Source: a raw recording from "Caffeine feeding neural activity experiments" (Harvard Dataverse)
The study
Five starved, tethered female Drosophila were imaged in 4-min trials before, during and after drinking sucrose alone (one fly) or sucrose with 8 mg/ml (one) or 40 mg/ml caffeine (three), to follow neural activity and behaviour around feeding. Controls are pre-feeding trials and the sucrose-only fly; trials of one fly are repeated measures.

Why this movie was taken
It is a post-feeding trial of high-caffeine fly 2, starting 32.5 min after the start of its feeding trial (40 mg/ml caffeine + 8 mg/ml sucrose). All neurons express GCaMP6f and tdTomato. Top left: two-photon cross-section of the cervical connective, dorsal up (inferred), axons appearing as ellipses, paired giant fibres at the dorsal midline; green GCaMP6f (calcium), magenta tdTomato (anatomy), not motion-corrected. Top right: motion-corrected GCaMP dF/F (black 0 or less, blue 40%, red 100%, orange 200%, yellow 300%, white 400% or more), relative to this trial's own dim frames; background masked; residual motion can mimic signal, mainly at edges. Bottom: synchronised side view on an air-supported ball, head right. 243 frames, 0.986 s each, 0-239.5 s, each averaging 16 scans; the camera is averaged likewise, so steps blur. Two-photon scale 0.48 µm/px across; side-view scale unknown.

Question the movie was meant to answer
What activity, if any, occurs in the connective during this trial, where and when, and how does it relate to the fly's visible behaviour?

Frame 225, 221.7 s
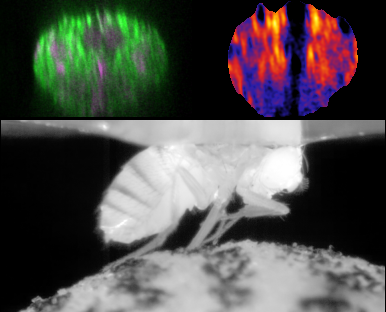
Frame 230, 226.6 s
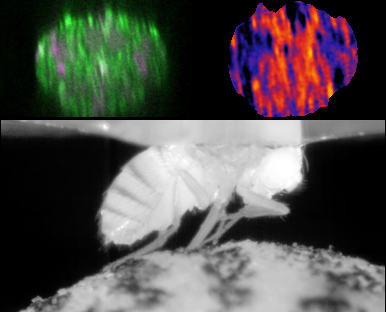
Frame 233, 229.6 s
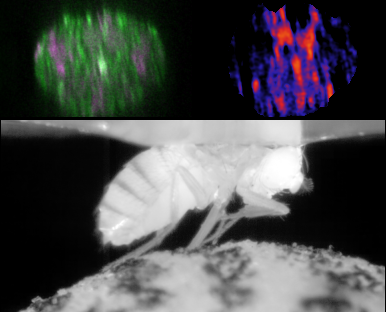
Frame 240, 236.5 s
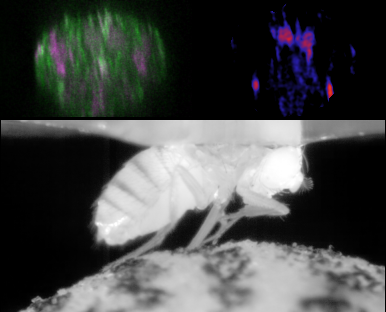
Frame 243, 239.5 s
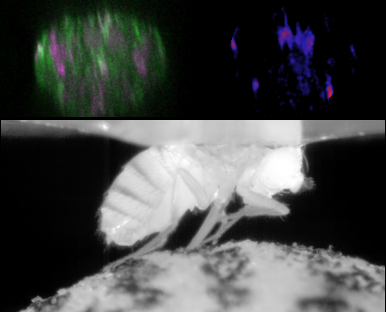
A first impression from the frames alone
Seconds-long recruitment wave moves across the connective from dorsolateral to ventral and then midline axons. Seen: dorsolateral and lateral axons are near their peak at about 220-221.7 s while the ventral third and midline are weak. By 225.6 s ventral and giant-fibre regions are strong. The midline group peaks last (notes: about 227.6-228.6 s) as lateral axons already fade. No earlier bout recruits the ventral and midline regions like this. Established: action potentials cross such a cable in milliseconds, so an order over seconds across it is not conduction. Inference: a slow brain or nerve-cord process recruits unrelated tracts in turn. Options include a shared motor or arousal state, seizure-like spread, an ionic or modulator wave, or caffeine-sensitive calcium release. tdTomato stays nearly constant, which argues against a plane shift. Caffeine cannot be credited from this trial alone.

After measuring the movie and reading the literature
Known caffeine-linked calcium wave crosses fly neck
About 36 minutes after a strong caffeine meal began, calcium rose in the upper and side nerve fibres of one fly's neck, then about six seconds later in the lower and giant fibres and last in a small midline group, a kind of wave that the experimenters had already published.

The wave is real, and it is the main caffeine result of the paper behind these data. What causes it is untested here: there is no voltage, potassium or drug-block test, and one wave in one of six movies.

Near the end of this trial, about 36 min after the feeding trial began, almost the whole neck connective lights up. Mean dF/F reaches 0.98 at frame 228 against a trial median of 0.17. I registered raw green on the tdTomato image and took a ratio. The order holds: dorsomedial axons reach half-rise at 215 s, lateral at 216 s, giant fibres and ventral axons at 222-223 s, and a small midline spot at 225 s. Dorsal and lateral axons have halved by 226-227 s; the giant fibres stay up until 236-238 s. tdTomato rises 7-18%, far less than GCaMP, and image shape stays correlated at 0.99, so movement or a changed plane is unlikely. One-second averaging cannot create a six-second order.

Pixel onsets fall into two groups, near 216-218 and 223 s, under six definitions; a fixed threshold gives a more graded border, so I do not claim separate blocks. The early wave has the spatial pattern of earlier bouts (r up to 0.96), and then changes. I infer a discharge that grew and engaged most other axons, but bout size did not grow steadily. Ionic failure remains a serious rival: locust potassium waves travel faster than this and stop at connectives, which weakens it without excluding it.

Legs are quieter than usual, but the head is not: a feathery appendage, probably the arista, withdraws from view at frames 227-230 only, with its minimum at the calcium peak. That is one coincidence.

None of five other movies has the wave. Four are pre-feeding or early trials, where absence is expected. The fifth, another high-caffeine fly at 32 min, is quiet although within the window.

Hermans et al. 2022 (PMC9411199) report waves more than 29 min after feeding, only in high-caffeine flies, crossing the entire connective in the order dorsomedial, dorsolateral, ventral, giant fibres last and sustained, with a rigid pose and micromovements. Captions say Fig. 4h-j plots regional traces and peak times. They leave calcium release versus firing open. The first reader's refusal to credit caffeine from one trial is sound; the paper supplies the group comparison (three flies per condition, P = 0.04).

Left over are the late midline spot and the head movement. My idea that the spot is released when dorsomedial axons fall silent failed: 1 of 7 earlier bouts.

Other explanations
1. Spreading depolarization or potassium disturbance with its source in ganglion or brain, about 30%. For: seconds-long near-global recruitment, a partly graded border, then a fall to below F0 in lateral axons and in dorsomedial axons (-0.12 to -0.17); repeated surges with coma in poisoned fly brain and locust ganglia. Against: locust surges did not pass along connectives and spread at about 2 mm/min, which would cross a roughly 55 µm connective in under 2 s, against 6-8 s here; half-decay here is seconds, against a 64 s surge half-width after K+ injection. Species and signal differ, so this weakens it but does not exclude it; a source outside the plane remains possible.
2. Ryanodine-receptor calcium release without firing, about 12%. The paper names it and calls it perhaps unlikely after ingestion. The head movement at the peak leans against a change without firing, but is one coincidence. Untested.
3. Ordinary motor or arousal bout, about 5%. For: head motion is at the 91st percentile and ball motion spikes once, near frame 225 (5.23 against a median of 1.73). Against: legs at the 7th percentile; walking in the low-caffeine pre-feeding movie gives only 0.39-0.42.
4. Motion, focus or display artefact, about 3%. For: the head moves at the peak and tdTomato rises up to 18%. Against: same order in the tdTomato ratio, image correlation 0.99, shift under 3 px.

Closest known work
Nearest: PMC9411199 (opened): same dataset, same event class, same regional order. Left over after it: the midline spot peaking later, the two-phase onset times, and the head appendage withdrawing at the peak (which may be one of its 'micromovements').
PMC2137934 (opened in passages): locust ganglion potassium surges; same: slow, repetitive, propagating; differs: potassium not calcium, other stressors, stops at connectives.
PMC3236231 (opened in passages): ouabain-treated flies with repetitive comas and brain potassium surges; same: global disturbance under a toxin in adult flies; differs: propagation not measurable, no connective, no caffeine.
PMC4749298 (not opened, search listing only): calcium imaging of seizure-like activity in Drosophila.

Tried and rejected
My first reading that the midline spot is released whenever dorsomedial axons fall silent: its anticorrelation (r = -0.46 over frames 1-205) is mostly the first minute (-0.72; then -0.21 and -0.20), and it reaches over 0.4 near the following trough in only 1 of 7 earlier bouts (0.43, 0.31, 0.13, 0.11, 0.08, 0.10, 0.29). Rejected.
A strictly two-block onset: narrowed, since a fixed threshold gives a more graded profile.
My earlier wording that the fly hardly moves: narrowed; head motion is high.
Motion or focus as cause (registration, tdTomato ratio), repeated frames: rejected.
Regional lag in earlier bouts: lateral, ventral and giant-fibre traces have zero lag to dorsomedial at 1 s resolution; weak evidence, since ventral and giant-fibre signals there are small (0.04-0.29) and may include blur.
Other reports of caffeine waves in the neck connective: none found besides the source paper in these searches.

